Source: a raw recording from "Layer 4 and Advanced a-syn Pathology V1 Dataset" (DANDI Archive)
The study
Alpha-synuclein preformed fibrils, which seed Lewy-like aggregates, were injected into mouse primary visual cortex (V1), and neuronal calcium was imaged there in vivo months later. One group (Scnn1a-Cre:GCaMP8s, 3-6 months) targets layer 4; another (Thy1-jRGECO1a) an advanced stage of pathology.

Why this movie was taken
It is one of many recordings, a spontaneous activity run 3 months after injection in a live Scnn1a-Cre:GCaMP8s mouse. The file does not say whether this mouse got fibrils or was a control. Two-photon imaging of GCaMP8s, mainly in layer 4 excitatory neurons; it brightens when they fire and does not label aggregates. Left: fluorescence, fixed contrast. Right: rise above baseline (dF/F against each pixel's 30th percentile in this clip), 0% black to +95% white; fine speckle is noise and embossed edges are tissue motion. The clip covers 59.6 s, 150 frames about 0.4 s apart, each averaging 4 raw frames (10 per second), so brief events are blurred. It is an excerpt (raw frames 1512-2111 of 3000), rigidly aligned and smoothed, with no bleaching correction. Depth and scale are not recorded; the picture may be rotated or mirrored.

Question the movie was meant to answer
During a spontaneous run, which neurons in this V1 field change calcium, how often, and are the changes separate or shared?

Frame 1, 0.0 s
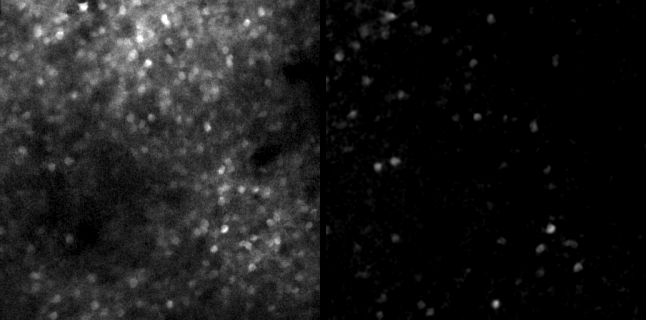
The layer 4 excitatory neurons of V1 seen here are the main cortical target of visual thalamic input, and they also excite one another and drive upper layers while local inhibitory cells, unlabelled here, restrain them. When a neuron spikes, voltage-gated channels admit calcium, which binds GCaMP8s and brightens the soma, then fades over hundreds of milliseconds or more as pumps clear the calcium. In other work, alpha-synuclein fibrils template misfolding of the neuron's own synuclein and can disturb synapses and excitability. The run asks how these cells fire spontaneously, alone or together; since this mouse's treatment is unknown, nothing can yet be attributed to pathology.

At this moment the network is in a sparse state. A few dozen scattered somata stand above their own baselines, most of them modestly, while many other labelled cells stay near rest, so there is no field-wide burst. Active cells sit among silent neighbours, including a loose group within the dense patch opposite the brightest labelled region. Resting brightness is a poor guide to firing, as it also reflects expression and focus. The dark elongated gaps are probably blood vessels, and the broad dim zone may be shadowed or poorly labelled. Because the clip opens mid-recording, some raised cells may be decaying from earlier spikes.

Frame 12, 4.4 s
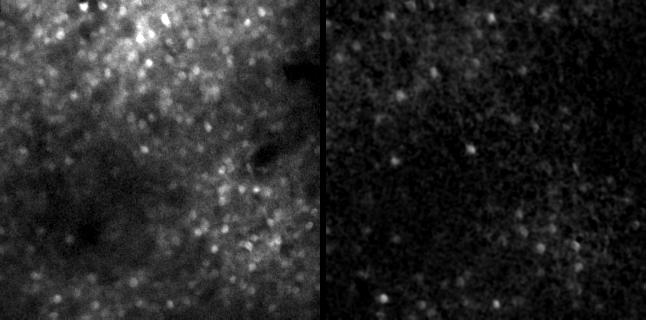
Activity passes between individual layer 4 neurons rather than gathering into a shared burst. One soma below the brightest labelled region peaks at about 2.4-2.8 s and has largely faded by 4.4 s, while another, nearer the field's centre, climbs from about 2.4 s and is among the strongest now. Such staggered timing suggests that each cell reaches threshold on its own mix of thalamic and recurrent input, with inhibition probably limiting spread.

Calcium also lasts for different times. Of two adjacent cells raised at the start, one returns to baseline while its partner stays elevated. A neuron near the field's edge rises by 1.6 s and stays high for nearly 3 s, longer than a single GCaMP8s transient normally lasts, so it is probably firing repeatedly. One soma in the dense patch dims, then brightens again near 2.4 s.

The faint diffuse rise now could be neuropil activity, but similar haze comes and goes between frames, and slight tissue motion could produce it.

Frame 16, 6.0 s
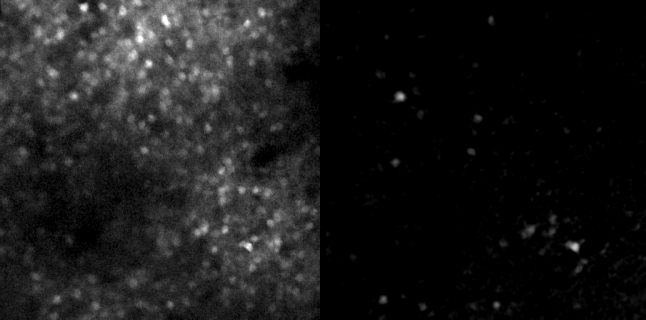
The layer 4 cells keep handing activity on, and two somata now lead. A neuron below the brightest labelled region builds from 4.4 s to a peak near 5.2 s and stays high to 6.0 s, a stepwise climb that suggests several spikes adding calcium faster than pumps clear it. In the dense patch, a soma, or two touching ones, jumps mostly between 4.8 and 5.2 s, as a short burst would, then eases. Several close neighbours are modestly raised alongside it, so shared local input is possible, though others in the patch stay quiet or fade.

The strong cell near the field's centre declines steadily from 4.4 s, consistent with calcium clearance after firing stops, while a nearby cell rises at 5.2-5.6 s.

The diffuse signal drops across the field by 6.0 s. Neuropil activity may be falling, but vessel outlines also change, so a slight focus shift probably contributes and may exaggerate dimming in individual cells.

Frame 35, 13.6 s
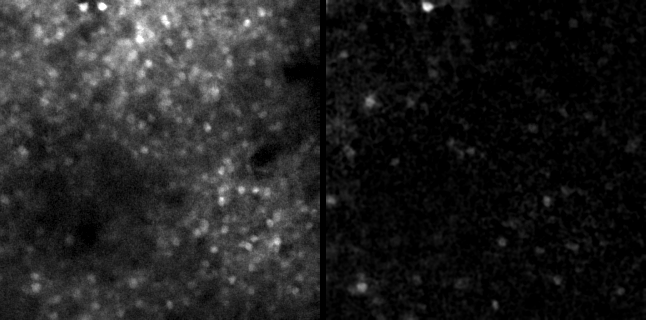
The layer 4 cells keep turning over without a shared burst. The dense-patch leader fades in steps, still above baseline at 12.4 s. One GCaMP8s transient should clear sooner, so trailing spikes probably keep adding calcium. Around it, one patch neuron rises near 11.2 s and another near 12.4 s, so neighbours take turns. The other leader is dim by 9.6 s, while a soma below it is highest at 8.4 s, sinks by 11.2 s and rises again at 12.4 s, probably firing repeatedly.

Between 12.4 and 13.6 s, at least three widely separated neurons brighten, most strongly one at the edge of the brightest region. Common drive, perhaps arousal, is possible, but most cells do not join. Tissue displacement, evident in the alignment margin at 13.6 s, could contribute, especially at the field's edge.

Diffuse signal rises over the patch at 9.6 s and is gone by 11.2 s; this could be local neuropil activity, though focus change remains possible.

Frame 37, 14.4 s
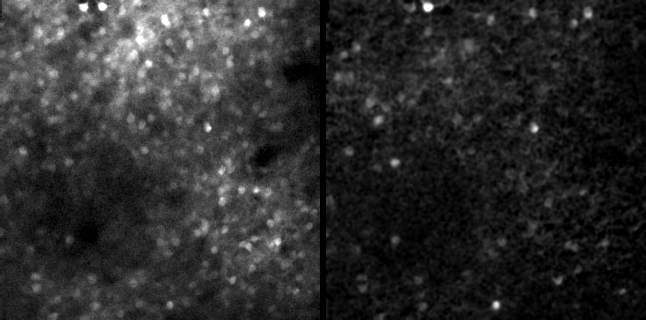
The layer 4 network moves to a broader, loosely shared rise, the closest so far to joint activity, though most somata still stay near rest. Two widely separated neurons, one at the margin of the dim zone and one near the edge beyond it, jump by 14.0 s and remain high at 14.4 s. A soma between the bright region and the dense patch follows, rising mostly between 14.0 and 14.4 s, as do several cells at the far end of the bright region. This staggering over 0.4-0.8 s suits a common excitatory drive that each cell converts to spikes at its own time, though chance overlap is possible.

Meanwhile one cell raised at 13.6 s fades as its close neighbour brightens, and another near the opposite edge also fades, while the strongest, at the bright region's edge, stays high.

Diffuse signal also climbs, probably partly neuropil input, but 13.6 s was unusually dark and tissue motion persists, so recovering focus may exaggerate the smaller rises, especially near edges.

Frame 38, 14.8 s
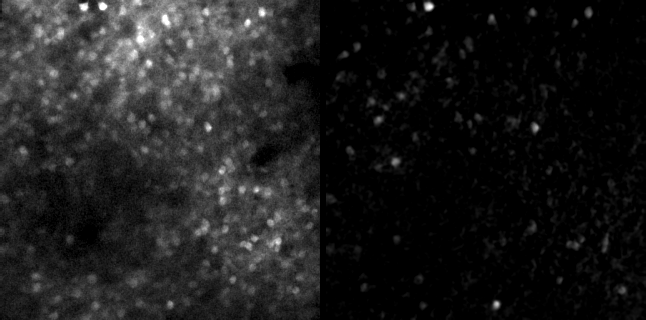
The shared rise does not grow into a network burst; what persists is a few separately active layer 4 neurons. The strongest, at the bright region's edge, stays high, as do the two widely separated cells that jumped by 14.0 s and the soma between the bright region and the dense patch. They stand out even as the surrounding signal collapses, so their calcium rises are probably real, sustained by slow clearance or further spikes.

Several weaker cells at the far end of the bright region dim, while one soma just below that region holds or rises slightly against the falling background, and another near the dense patch's outer edge emerges modestly.

The diffuse signal falls almost everywhere within 0.4 s, including the sparsely labelled zone, while a vessel outline changes. Reduced neuropil activity may contribute, but a focus shift or other motion is likelier, which weakens my earlier reading of the 14.4 s haze as neuropil input and of the weakest rises as common drive.

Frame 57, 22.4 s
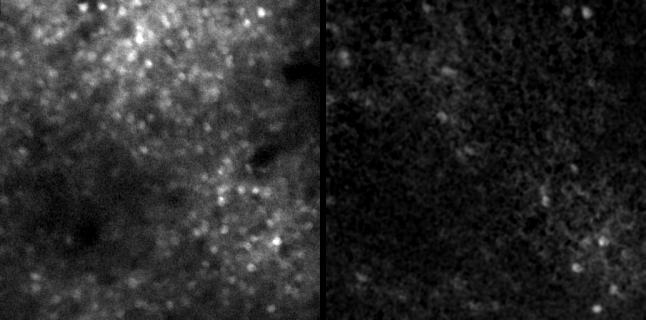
The layer 4 network quiets after the earlier rise. The cell at the bright region's edge stays high until about 18.4 s and is faint by 20.0 s, the quietest moment here, as calcium clearance outpaces new spikes.

Meanwhile, near the field's centre, one soma is strong by 16.0 s and a close neighbour joins by about 17 s. The neighbour fades faster, so shared local input is possible but their firing differs. A small cluster toward the far edge rises and falls over the same seconds.

In the dense patch and just beyond, three neurons are raised at 17.6-18.4 s, low at 20.0-21.2 s, and raised again at 22.4 s. Both times, resting cells far from the patch change brightness too, in the same field-wide pattern, faintly at 17.6 s and more strongly at 22.4 s. A small movement of the tissue in depth would do this, bringing the same cells nearer the imaged plane twice, so the repeat is not good evidence for common input or mutual excitation.

The diffuse rise and blurred somata at 22.4 s fit the same movement, though some neuropil activity is possible.

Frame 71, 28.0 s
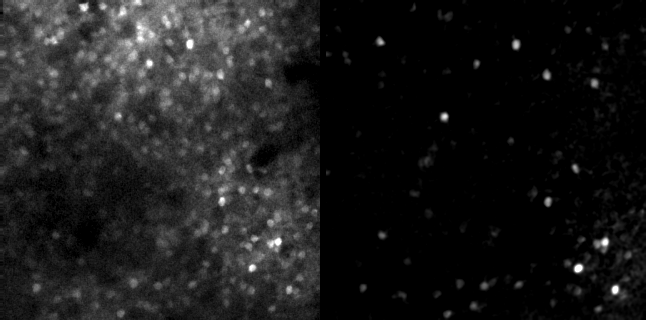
The imaged layer 4 tissue probably shifts in depth here, so most of the apparent switch to sustained firing cannot be taken as such. Between 22.0 and 23.2 s the resting pattern of cells changes across the whole field, even far from active neurons. Compared with 18-22 s, about as many soma-sized spots have dimmed by 24-28 s (166) as have brightened (144). Sparse firing would mainly add bright cells, whereas movement in depth exchanges one set for another, and realigning the picture sideways does not restore the earlier pattern. In awake mouse V1 such shifts can reach several microns (PMC7318612).

Three dense-patch neurons step up with this change and remain high through 28.0 s. They may have come closer to the imaged plane, with or without extra spikes, so neither recurrent excitation nor shared input can be inferred.

Some rises stand apart. Two widely separated neurons, one on the bright region's vessel side and one in the patch, brighten together at 26.0 s and lose about half their signal within 0.8 s, as brief bursts would. A bright-region neuron and one below it strengthen most at 26.4-27.6 s. They stay crisp as the diffuse signal collapses by 28.0 s, so haze is not their source.

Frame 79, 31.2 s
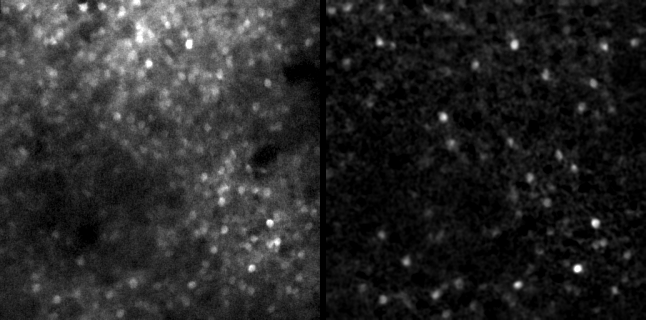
The dense patch's raised cells now come apart one by one. Of its three persistently bright neurons, one stays high, a second loses most of its signal by about 29-30 s, and a third sinks more gradually to a faint level by 31.2 s. Each could have its own balance of spiking and clearance, but the field's resting pattern is also drifting slowly back, and cells at different depths would then leave the imaged plane at different times. Their separate endings therefore say little about their inputs.

Clearer firing appears elsewhere. A bright-region neuron brightens to a peak at 29.6-30.4 s, and between 28.8 and 29.6 s thin processes extend from opposite sides of its soma, the first branch-like signal in these notes. The processes strengthen as the soma does and fade first, as expected when spikes spread calcium into thin dendrites, although a depth change could also reveal them.

A patch neuron close to the fading second cell, only slightly raised at 29.2-30.0 s, jumps by 30.8 s and stays high, as a burst of spikes would produce. Its course does not follow the field's drift. At the patch's inner edge, one soma declines as a near neighbour rises modestly; independent inputs or the drift would look like a handover.

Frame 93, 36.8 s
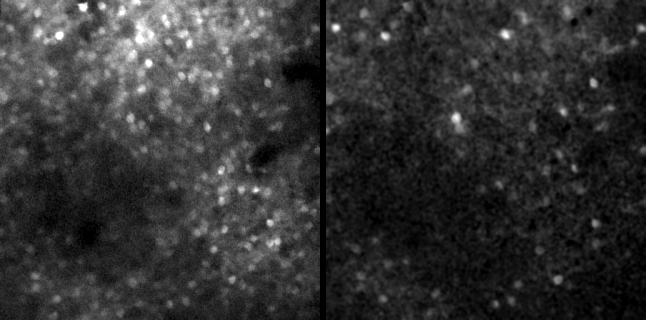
The dense patch's bright cells fade, while new firing appears in the bright region and the tissue just below it. Of the two strong patch neurons, one falls mostly between 32.0 and 34.0 s, in step with a field-wide return of the resting pattern toward its earlier state, so it has probably drifted out of the imaged plane. The other, which had jumped sharply by 30.8 s, stays high to about 34.0 s and sinks to a modest level by 36.8 s, as expected when clearance outpaces new spikes, though the drift may help.

Three dispersed bright-region neurons step up within about half a second at 33.2-33.6 s. They share little with the field's slow drift, so their overlap probably reflects firing, perhaps on common input. One of them dips and strengthens again at 36.0 s while the second climbs further, so their later firing differs.

Below the bright region, the previously active soma is faint by 33.2 s, then a close neighbour rises at 34.8-36.0 s and becomes strong by 36.8 s. Offsets of a second or more are far longer than synaptic relay, which argues against direct handover.

One neuron near a vessel remains raised throughout. The diffuse rise at 36.8 s could be neuropil activity or another movement effect.

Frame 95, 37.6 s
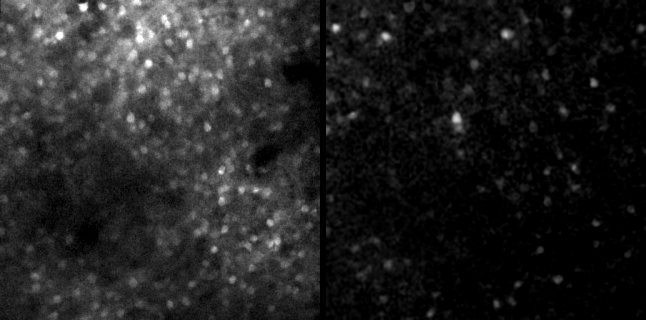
The layer 4 field settles back into a sparse state in which a handful of neurons keep their calcium high. The strong soma below the bright region stays near its peak, and the cell touching it remains modestly raised, so the two may share input, though light spilling from the brighter cell could contribute. Three dispersed bright-region neurons also hold, and one near a vessel eases only slightly. Clearance or further spikes could sustain them over this short interval.

Other cells diverge. A neuron between the bright region and the dense patch fades mostly by 37.2 s, while two in or near the bright region hold or become clearer against the falling background. This mixture again suggests separate drives.

The diffuse signal drops in two steps, first on the vessel side, then across the field, so the 36.8 s haze was not purely a single-frame effect. Waning neuropil activity is possible, but altered vessel outlines make a focus shift a likely contributor.

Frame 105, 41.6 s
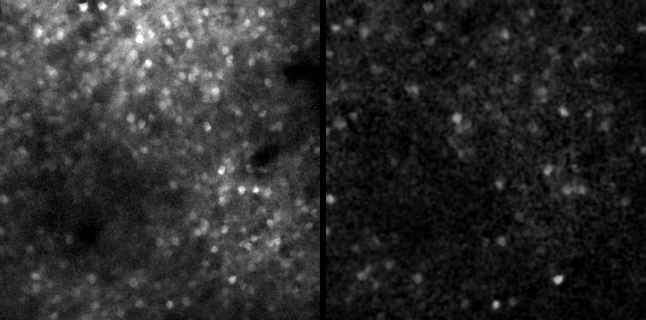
Individual layer 4 neurons go on trading activity, with new rises in the dense patch and near the field edge beyond it. The three dispersed bright-region neurons fade on separate schedules, one mostly by 38.4 s and another only after about 40.8 s. The strong soma below them declines slowly, so trailing spikes probably slow its net calcium loss. Another soma nearby is clear only around 38.8 s, as a single brief burst would be.

A neuron between the bright region and dense patch strengthens again by 38.8-39.6 s and stays high. Around 40.0-40.4 s, two somata beyond the patch strengthen together, while one within it, already rising, climbs further. The two beyond the patch brighten against dark surroundings within about 0.8 s, faster than the resting pattern changes, so firing is likely; common drive is possible, but most neighbours do not join.

The tissue has returned close to its depth in the first 11 s. One of the two cells beyond the patch was bright then, lost while the depth differed, and is visible again now, so part of this apparent regional shift is probably a change in which cells are in view. Diffuse signal spreads by 41.6 s and may be neuropil or movement.

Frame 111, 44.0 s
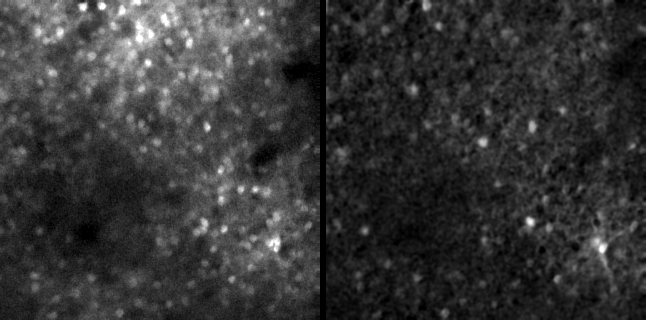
A cell in the dense patch shows calcium in its branches as well as its soma, just as the tissue begins to shift in depth again. A faint web of fine processes appears around it at 43.6 s, and by 44.0 s two touching bright somata carry several thin radiating branches. In a layer 4 neuron, a strong burst could do this as back-propagating spikes open dendritic calcium channels. However, the field's resting pattern starts changing at 43.6 s, so the branches may also have swept through the imaged plane, and their apparent lead over the soma cannot be trusted as a sequence of events. Astrocytes can look similar, but off-target expression would be needed, so cell identity stays open.

At the patch's inner edge, a diffuse cluster brightens from 42.4 s, then one soma dominates by 43.2-43.6 s and stays fairly high. A neuron between the patch and bright region rises by 42.0 s and persists, while one nearer the field's centre jumps from baseline within one 0.4 s frame at 44.0 s, too fast to come from the slow drift alone. The two cells beyond the patch fade at different rates, so their earlier joint rise did not become a lasting shared state.

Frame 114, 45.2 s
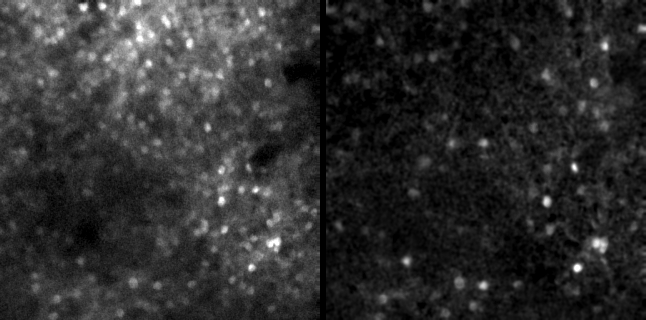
Many layer 4 cells brighten within a second, but this is probably not wider recruitment: the tissue is moving back to the depth it occupied around 24-32 s. From 43.6 to 45.2 s the resting pattern of cells far from the active ones returns toward that earlier pattern. Two dense-patch somata, one at its upper part and one at its outer side, appear by 44.4-44.8 s alongside an elongated cell next to the vessel, and all three were bright in that earlier period. Several cells along the vessel side of the bright region also become clearer. They brighten as diffuse signal falls, so haze cannot explain them, but a depth change can. Some may be firing too, since spikes and depth cannot be separated here, and a slowly rising shared drive need not be invoked. The patch's inner-edge soma loses much of its signal over the same second.

The branched signal in the patch fades by 45.2 s while the bright spot resolves into at least two touching somata that stay high. Thin dendrites clear calcium faster than somata, which would suit a neuronal burst, but processes also leave a moving plane sooner than cell bodies do, so the order does not identify the cell.

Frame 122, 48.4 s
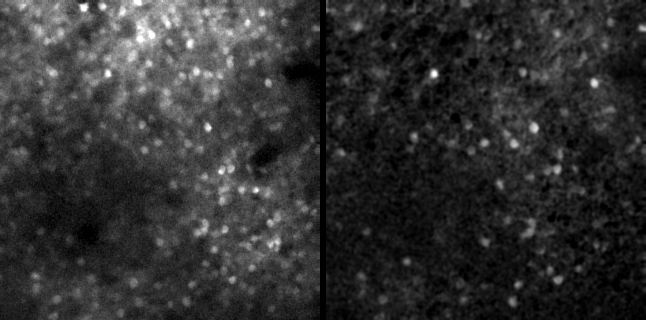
The dense patch's bright cells fade at different times as the tissue drifts on in depth, while a few neurons elsewhere fire. The upper patch soma and the touching pair lose most of their signal by about 46.4-46.8 s, and the outer soma and the elongated cell beside the vessel fade after that. The field's resting pattern moves away over the same 2-3 s, so cells at different depths would leave the imaged plane in turn. Their separate endings are therefore weak evidence about drive, and the touching pair's decline does not settle whether it is neuronal.

Firing is clearest in one bright-region neuron, which climbs from baseline to near its peak between 45.6 and 46.8 s, holds for about 2 s and does not follow the field's drift. A sustained run of spikes fits, because a single GCaMP8s transient would fade sooner. A neuron between the patch and bright region steps up by 46.4-46.8 s, and another within the bright region rises but fades by 48.0 s, so these cells fire for different durations.

A cell near the upper vessel dips, then strengthens again by 48.0 s. An adjacent pair at the patch's upper part rises by 47.2 s, only modestly.

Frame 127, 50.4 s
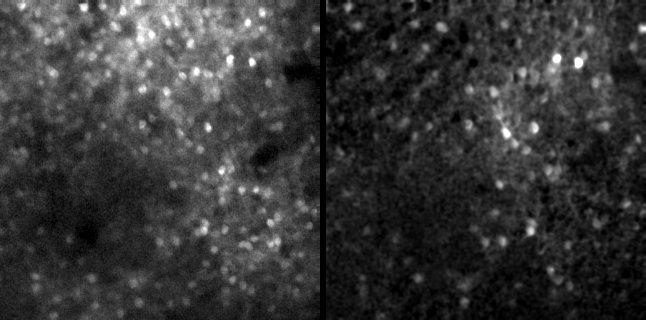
The layer 4 network turns over again: two neighbouring neurons on the vessel side of the bright region jump together by 49.6 s and stay high. Each gains most of its signal within about 0.8 s, faster than the field's drift in depth, so their near-simultaneous rise probably reflects firing on shared input. Further spikes or the new depth could keep them bright. A diffuse patch beside one appears by 48.8-49.2 s, before that soma peaks, so local synaptic or dendritic activity may precede its firing.

Between the bright region and dense patch, haze gathers near a row of somata from 48.8 s. One soma brightens stepwise from 48.4 to 50.0 s and seems to carry a thin process, while its adjacent neighbour fades. This is another branch-like signal, but this soma's brightness closely follows the field-wide change of resting pattern, which is nearly complete by 50.4 s. The cell and its process have probably drifted into the imaged plane, perhaps while active, so their order says little about an astrocyte or a dendritic event.

Meanwhile one bright-region neuron that had been strong loses much of its signal by 49.2 s, and the cell near the upper vessel drops by 48.8 s. A dense-patch soma strengthens by 49.2 s and persists.

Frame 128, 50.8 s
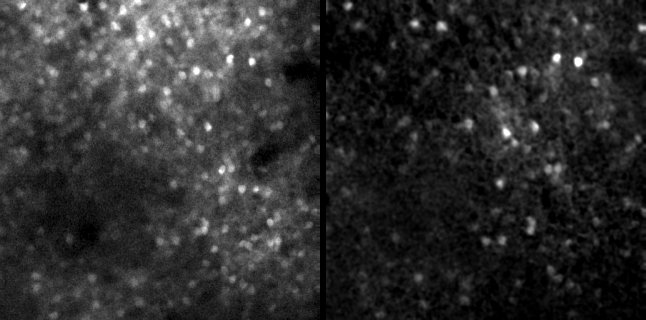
The active layer 4 neurons mostly hold their calcium while the signal around them falls, so this is persistence with modest turnover, not a new shared event. The two vessel-side neighbours stay strong, and the diffuse patch beside one of them weakens. The soma between the bright region and the dense patch also stays bright as its thin process fades. The process loses about a third of its signal, the same share as the surrounding tissue, so the fall is better explained by the diffuse background or a focus change than by calcium clearing from a dendrite, and it does not distinguish a neuron from an astrocyte.

Two neighbouring bright-region neurons brighten against this falling background, as does a cell nearer the vessel-side pair, so they have probably fired more. A dense-patch soma loses much of its signal meanwhile. At the patch's upper part, a blurred cluster resolves into two somata, which sharper focus could explain without new spikes.

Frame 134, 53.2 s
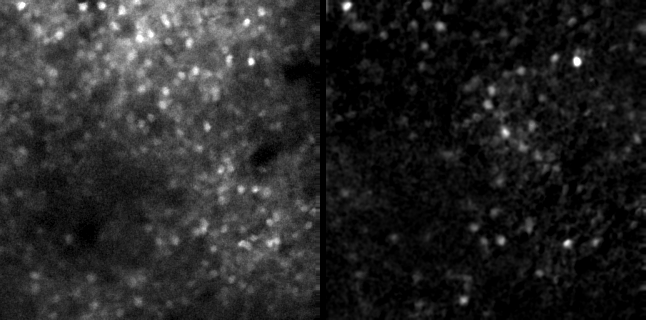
The layer 4 neurons that rose together now separate, as new, scattered cells become active. Of the two vessel-side neighbours, one fades mostly between 51.2 and 52.0 s while the other stays among the strongest, probably still spiking. The tissue's depth is fairly steady over these seconds, so this difference probably comes from the cells. If they shared an input at onset, it did not set how long each fired. Two bright-region neighbours and the pair at the dense patch's upper part also weaken. One dense-patch soma emerges by 52.4 s and is strong by 53.2 s, as is a cell at the far corner of the bright region, while one near the opposite field edge rises earlier and persists.

The soma with the thin process dims slowly, but its branch-like signal returns at 51.2 s and extends both ways from 52.0 to 52.8 s. It brightens and dims with the diffuse signal of the whole field, unlike the soma, and is nearly lost as the field darkens at 53.2 s. Overlapping neuropil or focus therefore accounts for much of its flicker, while the process itself may be a dendrite or part of an astrocyte.

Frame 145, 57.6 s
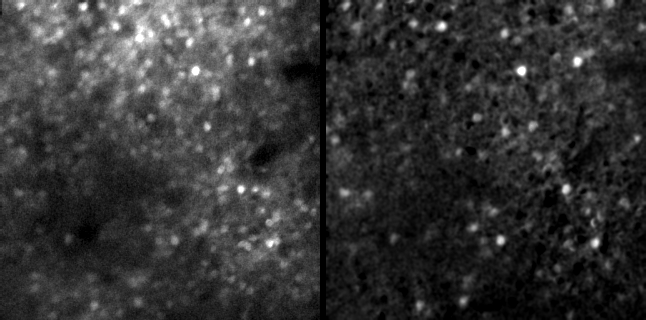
The layer 4 network hands over again, with each neuron following its own time course. A bright-region soma is only modestly raised until 55.2 s, then climbs to become the strongest by 57.6 s, as expected when repeated spikes add calcium faster than pumps clear it. Nearby, the vessel-side neuron that outlasted its partner eases only slightly, while a close neighbour, probably that partner, rises again at 54.0-55.2 s and is faint by 56.8 s. Even if they share some input, their firing durations differ again.

In the dense patch, one soma appears at 54.0 s, is strong by 54.8 s, eases and strengthens again at 56.8 s, suggesting two bouts of spiking. Below it, the leading soma fades by 54.8 s, and a neighbour rises from 56.0 s.

The branched signal reappears at 54.8 s with wider haze and weakens as the field darkens at 55.2 s. This favours a neuropil or focus contribution, while its soma fades gradually. The diffuse rise at 57.6 s accompanies tissue motion.

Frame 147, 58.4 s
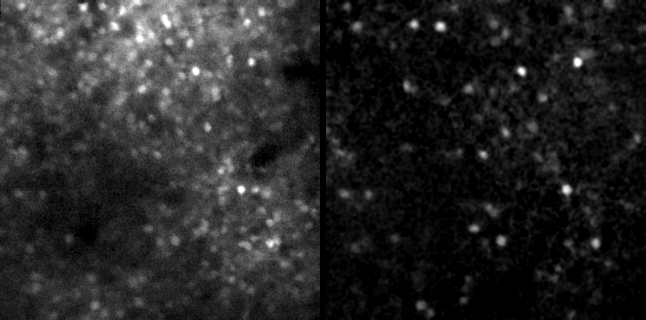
The layer 4 network keeps its strongest cells active while weaker neighbours turn over, with no shared burst. The leading bright-region soma eases only slightly, and the vessel-side neuron and one dense-patch soma stay high as the surrounding signal collapses. Further spikes or slow clearance could both sustain them over 0.8 s.

A neuron at the far end of the bright region jumps by 58.0 s beside one already raised, then eases, as a short burst would. They may share input, but their onsets differ. Two cells between the bright region and the dense patch emerge by 58.0 s and persist, while one nearby fades almost completely and another weakens. These opposite changes are hard to explain by the falling haze alone, although tissue motion could exaggerate them. Near the opposite edge, one soma strengthens as a neighbour dims, again favouring separate drives.

Diffuse signal falls in two steps. Waning neuropil activity is possible, but embossed edges disappear too, so the 57.6 s haze probably owed much to motion.

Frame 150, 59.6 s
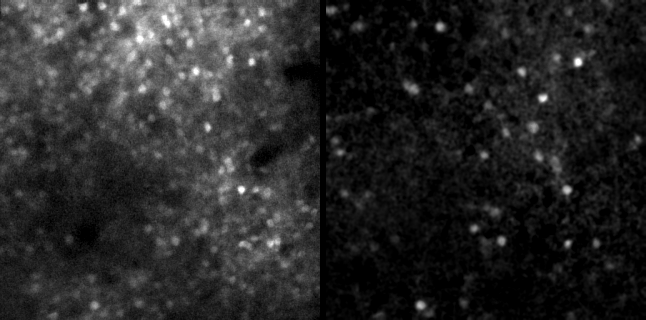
The layer 4 network ends the clip with individual neurons trading activity and no field-wide burst. The leading bright-region soma loses about a third of its signal between 58.4 and 59.2 s, as expected when clearance outpaces new spikes. A neuron below it climbs stepwise to become one of the strongest, probably through repeated firing. It is already rising while its neighbour is still high, so this need not be a direct handover. The vessel-side neuron stays high.

Near the opposite edge, one soma jumps by 58.8 s and persists. In the dense patch, one cell fades as a close neighbour emerges by 59.2 s. Several somata along the tissue leading into the patch strengthen modestly, some when the background is darkest, so haze alone cannot explain them; local shared input is possible. The diffuse rise at 59.6 s could be neuropil activity or a focus change.

Across this minute, sharp transients are mostly separate, with occasional small-group overlap. Many of the slow, multi-second plateaus after 22 s instead follow field-wide changes in which cells are in focus, so they do not measure firing. Without known treatment or controls, the clip says nothing about pathology.

